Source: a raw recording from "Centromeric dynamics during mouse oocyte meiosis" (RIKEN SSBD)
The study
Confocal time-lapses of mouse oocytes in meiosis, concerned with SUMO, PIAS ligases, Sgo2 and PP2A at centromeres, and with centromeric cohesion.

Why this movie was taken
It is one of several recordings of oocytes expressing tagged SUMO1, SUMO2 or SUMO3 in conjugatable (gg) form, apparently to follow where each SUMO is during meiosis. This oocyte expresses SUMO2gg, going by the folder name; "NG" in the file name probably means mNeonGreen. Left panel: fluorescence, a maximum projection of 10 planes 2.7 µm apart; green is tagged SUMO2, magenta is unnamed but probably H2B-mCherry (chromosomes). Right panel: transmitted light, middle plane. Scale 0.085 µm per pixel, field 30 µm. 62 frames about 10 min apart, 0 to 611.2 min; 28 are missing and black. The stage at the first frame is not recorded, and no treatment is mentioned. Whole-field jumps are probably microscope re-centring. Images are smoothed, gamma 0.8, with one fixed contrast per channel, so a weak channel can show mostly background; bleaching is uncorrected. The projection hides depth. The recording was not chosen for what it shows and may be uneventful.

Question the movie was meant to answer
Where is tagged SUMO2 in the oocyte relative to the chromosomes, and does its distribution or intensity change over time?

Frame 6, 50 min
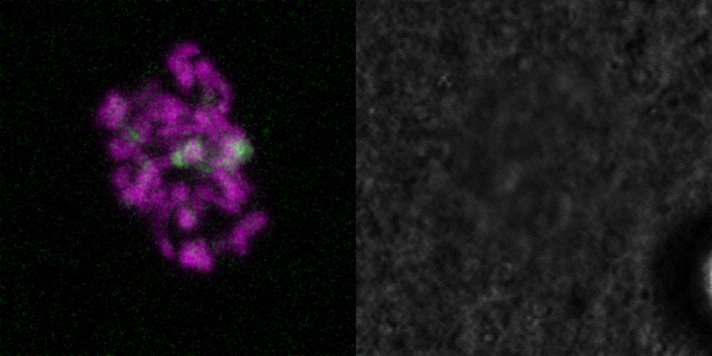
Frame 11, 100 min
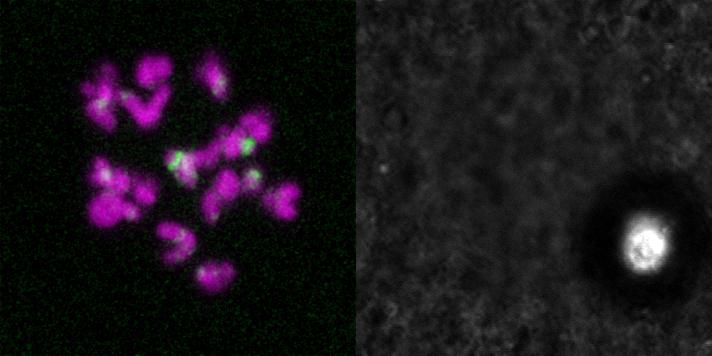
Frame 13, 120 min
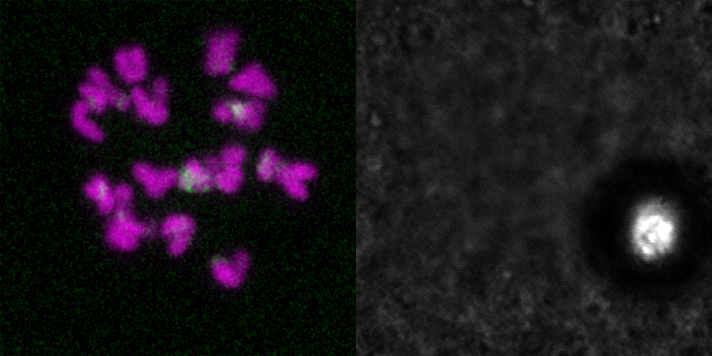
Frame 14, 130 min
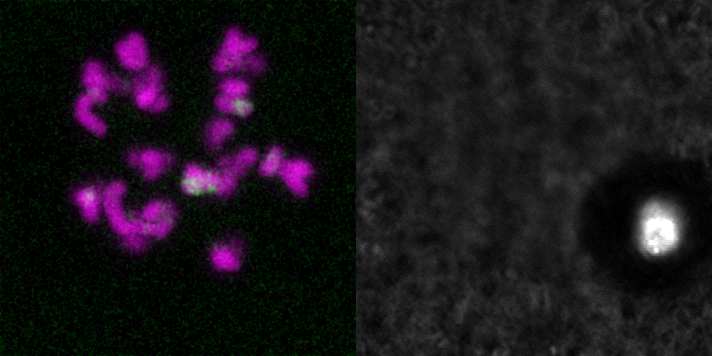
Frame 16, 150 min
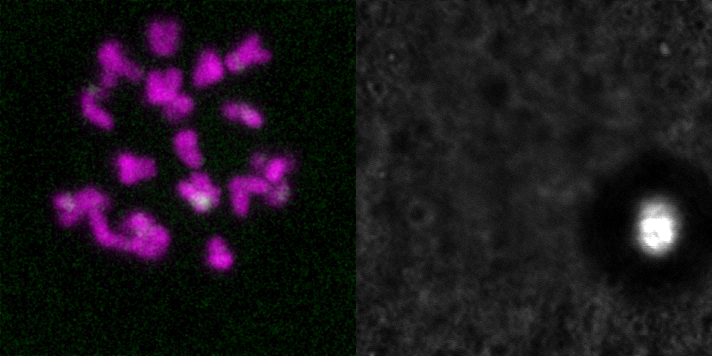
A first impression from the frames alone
SUMO2 stays on a small subset of bivalents instead of marking all centromeres equally. Seen: after envelope breakdown nearly all nuclear SUMO2 disperses, but a few bivalents keep strong patches while most show little. At 120-130 min a patch stays on the same edge of one central body, and at 220-230 min a spot stays at one end of an inner rod. Known: mouse centromeres lie near chromosome ends, and mouse nucleolar-organiser chromosomes differ from the rest in their perinucleolar position. Inference: some bivalents may inherit conjugates from perinucleolar chromatin or from the off-nucleolus chromocentre, giving a chromosome-specific rather than general centromeric mark. Projection overlap, coarse z-steps and uncertain matching across missing frames limit this.

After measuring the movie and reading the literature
SUMO2 lingers unevenly on chromosomes, then evens out
In one of four mouse egg cells carrying a tagged small protein called SUMO2, bright patches stayed on a few chromosome pairs for about three hours after the nucleus broke down and then faded, leaving a fainter, more even signal; the other three did not keep such patches.

The decisive tests could not be run. No centromere marker, chromosome FISH or non-conjugatable SUMO2 control exists in these movies, and the frames around nuclear breakdown are missing. What follows is therefore a description with an untested cause.

In one of four SUMO2 oocytes (L15), tagged SUMO2 remains on chromosomes in uneven patches after breakdown. Nearly every spot lies on chromatin (24/25 at 100 min, 18/18 at 120 min). The three brightest objects hold 52-61% of the signal at 100-150 min, and inequality is two to three times that of chromatin whichever segmentation settings are used. Ranks repeat over 10-30 min, in 8-14 matched objects per pair. One SUMO3 oocyte (L24) shows the same.

The first reader's wording is too strong. Some 10-15 spots are visible at 60-100 min, and most objects exceed background, so the bright few top a graded distribution. Brightness falls several-fold, and by 291-331 min inequality is about half. One bivalent cannot be followed from 100 to 230 min; direct matches across larger gaps are not significant. Spots show no preference for projected ends.

Three other SUMO2 oocytes do not keep patches. For two this is not a display effect: relative to each oocyte's own nuclear level, chromatin maxima are 0.06-0.07, below detection, against 1.0-1.1 in L15. The third could not be scaled. This speaks against a general or chromosome-specific mark.

Before breakdown, SUMO2 and SUMO3 lie in a few foci and perinucleolar arcs matching bright chromatin. Inheritance from these chromocentres is the best explanation, at about even odds. L10 and L8 have such foci without lasting patches, so foci alone do not suffice. An apparent faster loss from the brightest bivalents proved to be largely a ranking effect and is withdrawn. Aggregates of overexpressed SUMO are the main rival; round spots off chromatin occur in L8, L16 and SUMO1 L2.

Maximum projection with 2.7 µm steps can stack or miss patches, and probably shapes 50-70 min, when bivalents are merged. It is unlikely to produce stable ranks once they separate. The late even signal may include bleed-through; bleaching may add to the fading.

The nearest paper opened, PMC9194678, reports SUMO at pericentromeric heterochromatin and the perinucleolar rim of oocytes, then around chromosomes. What remains new is the unequal, fading load between bivalents in live oocytes, and its variation between oocytes. The source paper could not be read; its Fig 1E and S1D-E may show this.

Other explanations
1. Aggregates or nuclear bodies of overexpressed SUMO, attached to or projected over chromosomes: about 0.22. For: only 2 of 6 oocytes keep patches; single round spots in L8, L10, L16 and SUMO1 L2, off chromatin at times in L8, L16 and L2. Against: in L15 and L24 many irregular patches, nearly all on chromatin.
2. Chromosome-specific mark (NOR chromosomes or particular centromeres): about 0.08. For: ranks repeat over 10-30 min. Against: graded, evens out, absent in 3 of 4 SUMO2 oocytes. Identity untestable here.
3. Projection overlap or merged segments: about 0.12 as the main cause. A maximum projection with 2.7 µm steps can stack patches from different bivalents and can miss or dim a patch lying between planes. Strong at f6-f8 (green-red r 0.74-0.95). Against as sole cause: gini of green is 2-3 times that of red at f11-f19, when bivalents are mostly separate, and ranks survive movement between frames.
4. Bleed-through, noise or bleaching: about 0.05 for the patches. Bleed-through could make part of the late even signal (pixel correlation with red 0.45-0.63 in L15 and 0.47-0.75 in L24), so the evening-out may be patches fading into a red-correlated floor. Bleaching may add to the fading.

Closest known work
Nearest: PMC9194678 (opened, passages). Endogenous SUMO in mouse oocytes at pericentromeric heterochromatin in maturing and NSN oocytes, along the heterochromatin rim in SN oocytes, then around chromosomes after resumption. Same: source structures and chromosomal SUMO. Left as new: unequal, fading patches between bivalents in live oocytes, and oocyte-to-oocyte difference in whether they persist.
PMC11496499 (opened, passages): SUMO-2/3 nuclear in GV oocytes and on chromatin after GVBD, with Aurora-B. Differs: fixed; no bivalent-to-bivalent comparison in passages read.
PMC4616058 (opened, passages): states SUMO-2/3 concentrates at centromeres; no per-chromosome data in passages read.
PMC9913629 (opened, passages): Aurora B-SUMO at human mitotic centromeres, G2 to metaphase. Differs: cell type, and it rises rather than fades.
PMC10716162 (not opened, abstract opening only): satellites form nucleolus-associated chromocentres in oocytes; not SUMO.

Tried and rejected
Faster loss from bright bivalents: rejected after ranking by later frame and by mean. End placement of spots: no enrichment, inconclusive. Direct matches f13-f16 and f24-f27: not significant. Absolute comparison between movies: replaced by scaling to each movie's own intact-nucleus level (maximum projection, bleaching uncorrected, not possible for L16). Per-object statistics after f41 in L15 and for L10 and L16 at f1-f4: merged objects, not used. SUMO1 L2 composite: from f12 green is mostly off chromatin, as strands then rings; not pursued. Searches for chromosome-specific SUMO in oocytes found no direct precedent; they cover open titles and abstracts only.

